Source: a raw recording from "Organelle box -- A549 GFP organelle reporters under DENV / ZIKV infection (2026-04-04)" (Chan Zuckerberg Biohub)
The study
Live A549 human lung adenocarcinoma cells, each well carrying one GFP-tagged organelle marker, were imaged in 3D every 6 h on a spinning-disk confocal, either uninfected or infected with dengue or Zika virus, to follow organelles over time.

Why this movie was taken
It is one of 9 fields of the dengue-infected well A5; the same marker was filmed in one uninfected well (A4) and one Zika well (A6). Nobody chose it for what it shows, and it may be uneventful. Left panel: GFP-tagged PNPLA2, a marker for lipid droplets, as a maximum projection that may not span the cells' whole depth (reduced in size, gamma 0.7, fixed contrast; the brightest parts can saturate). Right panel: label-free phase of the same field, one plane. No channel reports which cells are infected. Five frames, at 0, 6, 12, 18 and 24 h after the first; filming began a few hours after virus was added, exact delay and dose not given. 0.352 µm per pixel. Cells can move, divide or detach unseen between frames. Bleaching, drift and focus are uncorrected; fields of one well may overlap and are not independent replicates.

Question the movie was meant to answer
Do the PNPLA2-GFP signal and the number, shape and appearance of the cells change over 24 h in the dengue-infected well, and if so, when and in which cells?

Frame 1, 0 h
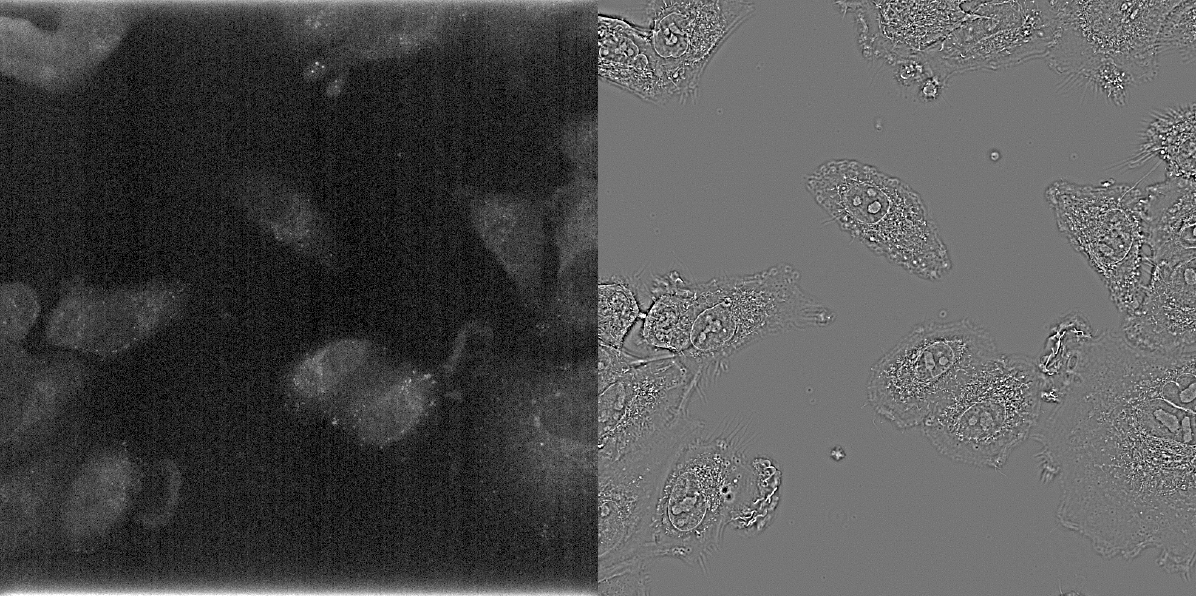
These A549 lung epithelial cells carry GFP-tagged PNPLA2 (ATGL), the lipase that starts breaking down stored triglyceride at the lipid droplet surface, releasing fatty acids for oxidation or membrane synthesis. Its signal reports where the lipase sits, not how much fat is stored or how active the enzyme is. In other work, dengue virus replicates on remodelled ER membranes, its capsid protein binds lipid droplets (PMC2760139), and infection can promote droplet consumption by lipophagy (PMC3185800). The movie therefore asks whether infection shifts the lipase or the droplets, and whether cells later round up or die.

At this first time point, a few hours after virus was added, most cells look healthy: they are flat and attached, with clear nuclei, prominent nucleoli and granular cytoplasm, and several extend fine filopodia or retraction fibres. They form loose clusters around open substrate, and one elongated cell stands alone. PNPLA2-GFP is dim and mostly diffuse, with small puncta in some cells, clearest in the touching central pair, that are probably lipase-coated droplets. Two cells carry a wrinkled, GFP-containing crescent on the outer edge of a thin lamella, probably a ruffled or folded margin rather than a dead neighbour. Two small round bodies with GFP puncta beside the upper cluster could be dead fragments. Death this early need not be viral, and nothing here identifies which cells are infected.

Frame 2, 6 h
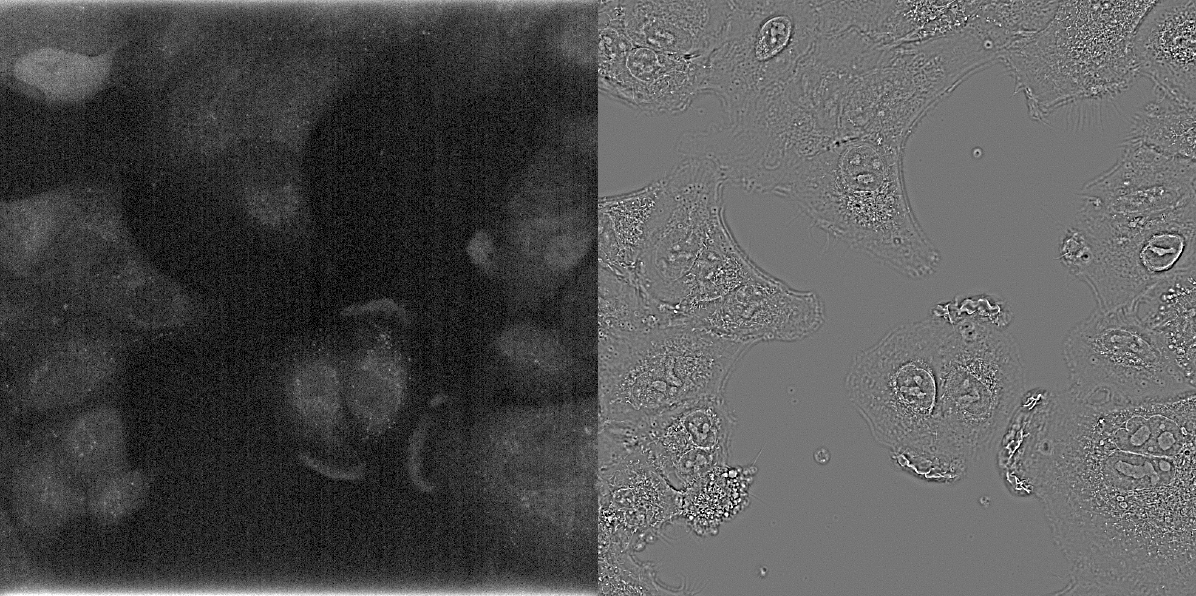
The A549 cells are spreading and migrating into the open substrate, so the culture still looks vigorous as infection has time to take hold. The upper cluster has reached the cell that stood alone, and the left cluster has broadened behind smooth, concave free edges, a shape typical of cells under contractile tension between anchored points. Division may have contributed, but no mitotic figure is visible at either time.

PNPLA2-GFP remains dim and largely diffuse. The central pair shows fewer distinct puncta, now mainly in one cell, which could mean fewer lipase-coated droplets or lost lipase, but bleaching or focus could do the same.

Wrinkled, GFP-containing crescents now cap both ends of the central pair, where none were before, and one still lines the edge of the large neighbour. Each sits on the outer rim of a healthy cell's lamella, so these are probably thick, ruffling or folded margins that cells remake within hours. One heavily blebbed or ruffled region at the lower left could be early death, but nothing ties it to dengue.

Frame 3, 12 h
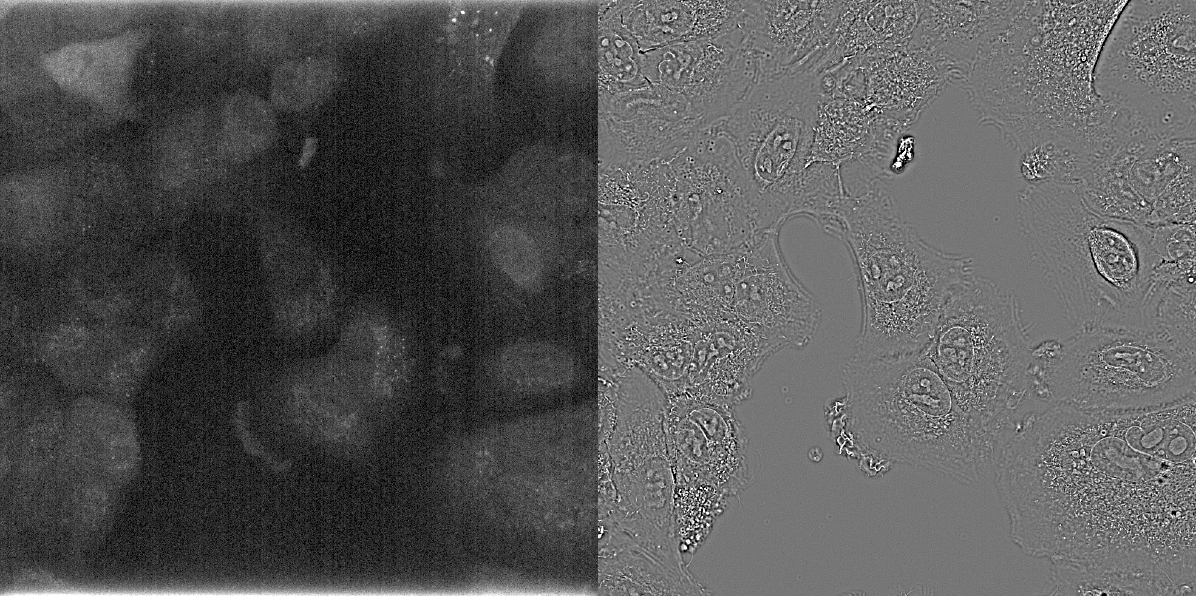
The A549 cells are still closing the gaps between clusters. An elongated cell now joins the upper cluster to the central pair, and a smooth concave edge, probably under tension, borders the open substrate between it and the left cluster. Most cells stay flat with clear nuclei, so there is no widespread cytopathic change, though that does not rule out infection.

PNPLA2-GFP is still mostly diffuse, but bright puncta now mark one cell at the upper right, and one cell of the central pair keeps its cluster. Lipase gathering on droplets is the likely explanation, by recruitment or droplet growth; a droplet-rich cell moving in or a focus change could also do it, and nothing ties it to dengue.

The central pair has lost its two end crescents, but one now runs along its outer lower edge, as expected of ruffles that collapse and re-form. A compact, refractile, GFP-containing clump about 13 µm long at the upper cluster's margin looks different and is probably a dead-cell fragment. The lower-left blebbed region now appears as a granular, tapering, attached lobe, weakening my suggestion of early death.

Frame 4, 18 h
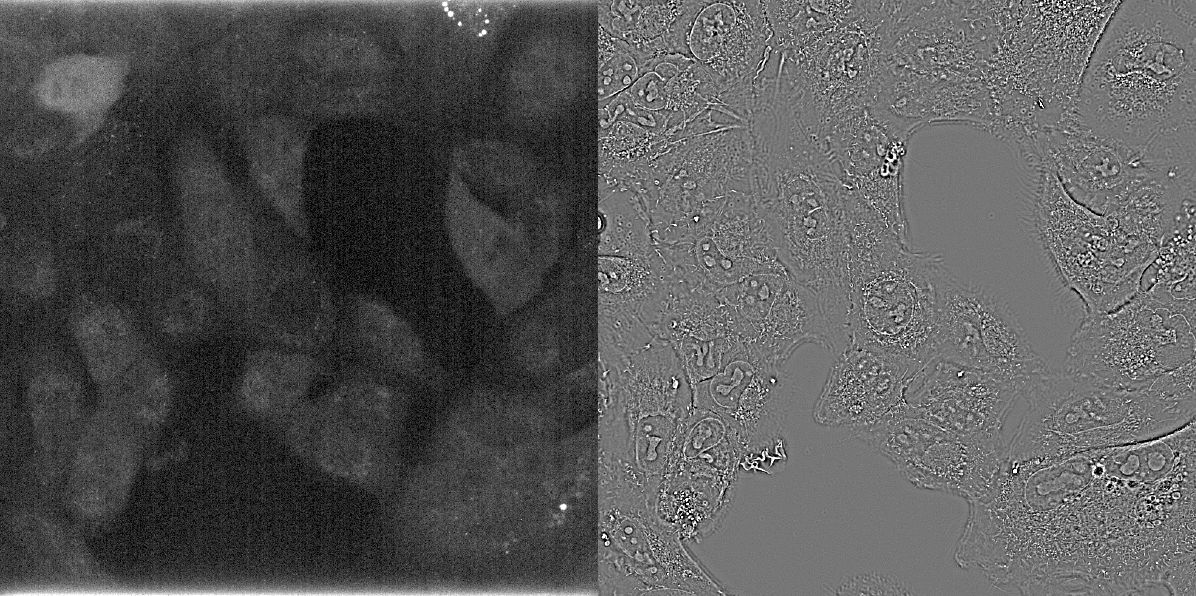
The A549 cells continue to close the gaps. The left cluster now meets the central cells, so most of the concave free edge between them is gone and the remaining open substrate is mostly split into two holes. Where the central pair lay, about four smaller, nucleated cells now sit together. Both cells probably divided between frames, although cells moving in could also explain it. Growth and migration evidently continue, whatever the infection status of these cells.

The large binucleate cell at the lower right changes inside. Clusters of small round bodies with dark cores, at most a few faint ones at 12 h, now lie beside its nuclei. PNPLA2-GFP has gained one intense spot and several faint ones at one cluster, but the other clusters have little signal. Lipase is probably concentrating on droplets at that cluster, while some of the other bodies may be fluid vacuoles or lysosomes. Puncta near the upper edge are also brighter and form an arc. The central cells have lost their distinct puncta, perhaps through dilution at division, droplet consumption or a focus change. These opposing changes do not suggest a culture-wide response, and without an infection marker none can be assigned to dengue.

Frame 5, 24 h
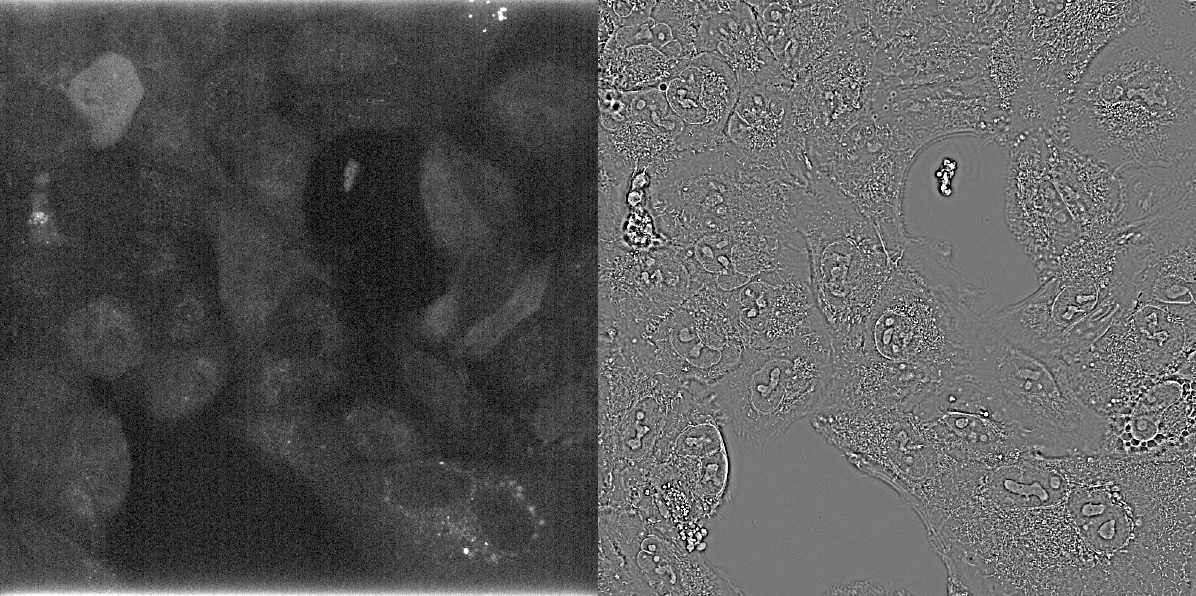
The A549 layer keeps closing its gaps: cells have narrowed the upper hole and filled the notch above the lower one. Most still have clear nuclei and lie flat, so growth and spreading outweigh visible damage.

PNPLA2-GFP changes most in the large lower-right cell, which its two nuclei and their nucleoli identify as the same binucleate cell, shifted inward. Many puncta now surround its nuclei, especially one, where phase shows matching bright granules, while the dark-cored clusters of 18 h are no longer evident. This strengthens the idea that lipase is gathering on several droplets, though lysosomes remain possible. Most other cells stay dim and diffuse.

A shrunken, blebbed body with bright GFP spots on the left is probably a dying cell. The small GFP-containing clump in the upper hole is probably the fragment seen at that margin since 12 h, now lying on open substrate. Near the right edge, large round bodies ring a nucleus without obvious GFP rims. Their dark interiors, unlike the bright, dense nucleoli, suggest fluid vacuoles more than fat. Flaviviruses can cause vacuolation and death, but so can stress, and no cell here is known to be infected. Over 24 h the changes remain cell-by-cell.

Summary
PNPLA2 (ATGL) starts triglyceride breakdown at the lipid droplet surface. Its GFP tag shows where the lipase sits, not how much fat is stored or how active the enzyme is. At 0 h the A549 cells form loose clusters with dim, mostly diffuse GFP and a few puncta, clearest in the central pair. From 6 to 12 h the clusters spread and begin to join, while the pair's puncta become fewer. By 18 h about four smaller cells occupy the pair's place, probably through unseen divisions, and by 24 h only two main gaps remain.

Strong puncta appear in few cells: near the upper edge from 12 h, and at the lower right from 18 h, where by 24 h they surround the nuclei of a large binucleate cell recognisable since 0 h. Lipase is probably gathering on droplets there. At 24 h one shrunken body on the left is probably dying and a cell at the right is heavily vacuolated, but most cells remain attached with clear nuclei.

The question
The movie answers this partly. Cell cover rises in every frame, from roughly 45% to 90%, and apparent cell number rises too, although division and immigration cannot be separated. PNPLA2-GFP does not change across the culture: typical cell brightness above background stays nearly flat. It becomes strongly punctate in the upper-edge cell (12–24 h) and the large lower-right cell (18–24 h), whereas the central pair's puncta fade (0–18 h). Probable death and marked vacuolation are limited to isolated cells at 24 h. Three fields of the uninfected well fill their gaps in the same way and also contain ruffled margins, occasional bright puncta and rare refractile, probably dying cells, so these features alone do not indicate dengue. Groups of very bright puncta at 18–24 h were not seen in those fields, but they come from only one or two cells here. No frame identifies infected cells, bleaching and focus limit small differences in brightness, and each condition is one well. The movie therefore cannot attribute any change to dengue; that needs replicate wells and an infection stain.

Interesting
1. At 24 h the large lower-right cell has dark nuclei ringed by puncta, whereas GFP overlaps the nuclei of many other cells, and the uniformly brighter upper-left cell lacks obvious puncta at 6–24 h. Lipase may move from a diffuse pool to droplets, independently of expression level. Confidence is moderate for the pattern and low for the cause, since cell thickness also affects a projection. Neutral-lipid and LAMP1 staining with z-stacks would test it.

2. The large vacuoles around the right-hand nucleus at 24 h lack obvious GFP rims and have dark, apparently low-density interiors. They are more probably swollen endosomes or ER than droplets. Another dengue field has a cell with even larger vacuoles at 24 h, and none as large was evident in three uninfected fields, but two cells in one well are only a lead. Confidence is high that they are present, low about their identity. Neutral-lipid, endosome and ER markers plus dengue NS3 staining would distinguish these and test for infection.

3. Wrinkled, GFP-containing crescents on lamella edges come and go between frames, with a new one on the left cluster at 18 h. They are probably ruffled or folded margins and occur in uninfected cells too, so they are not a sign of infection; confidence is moderate. Membrane-labelled imaging every few minutes would show how they form and collapse.

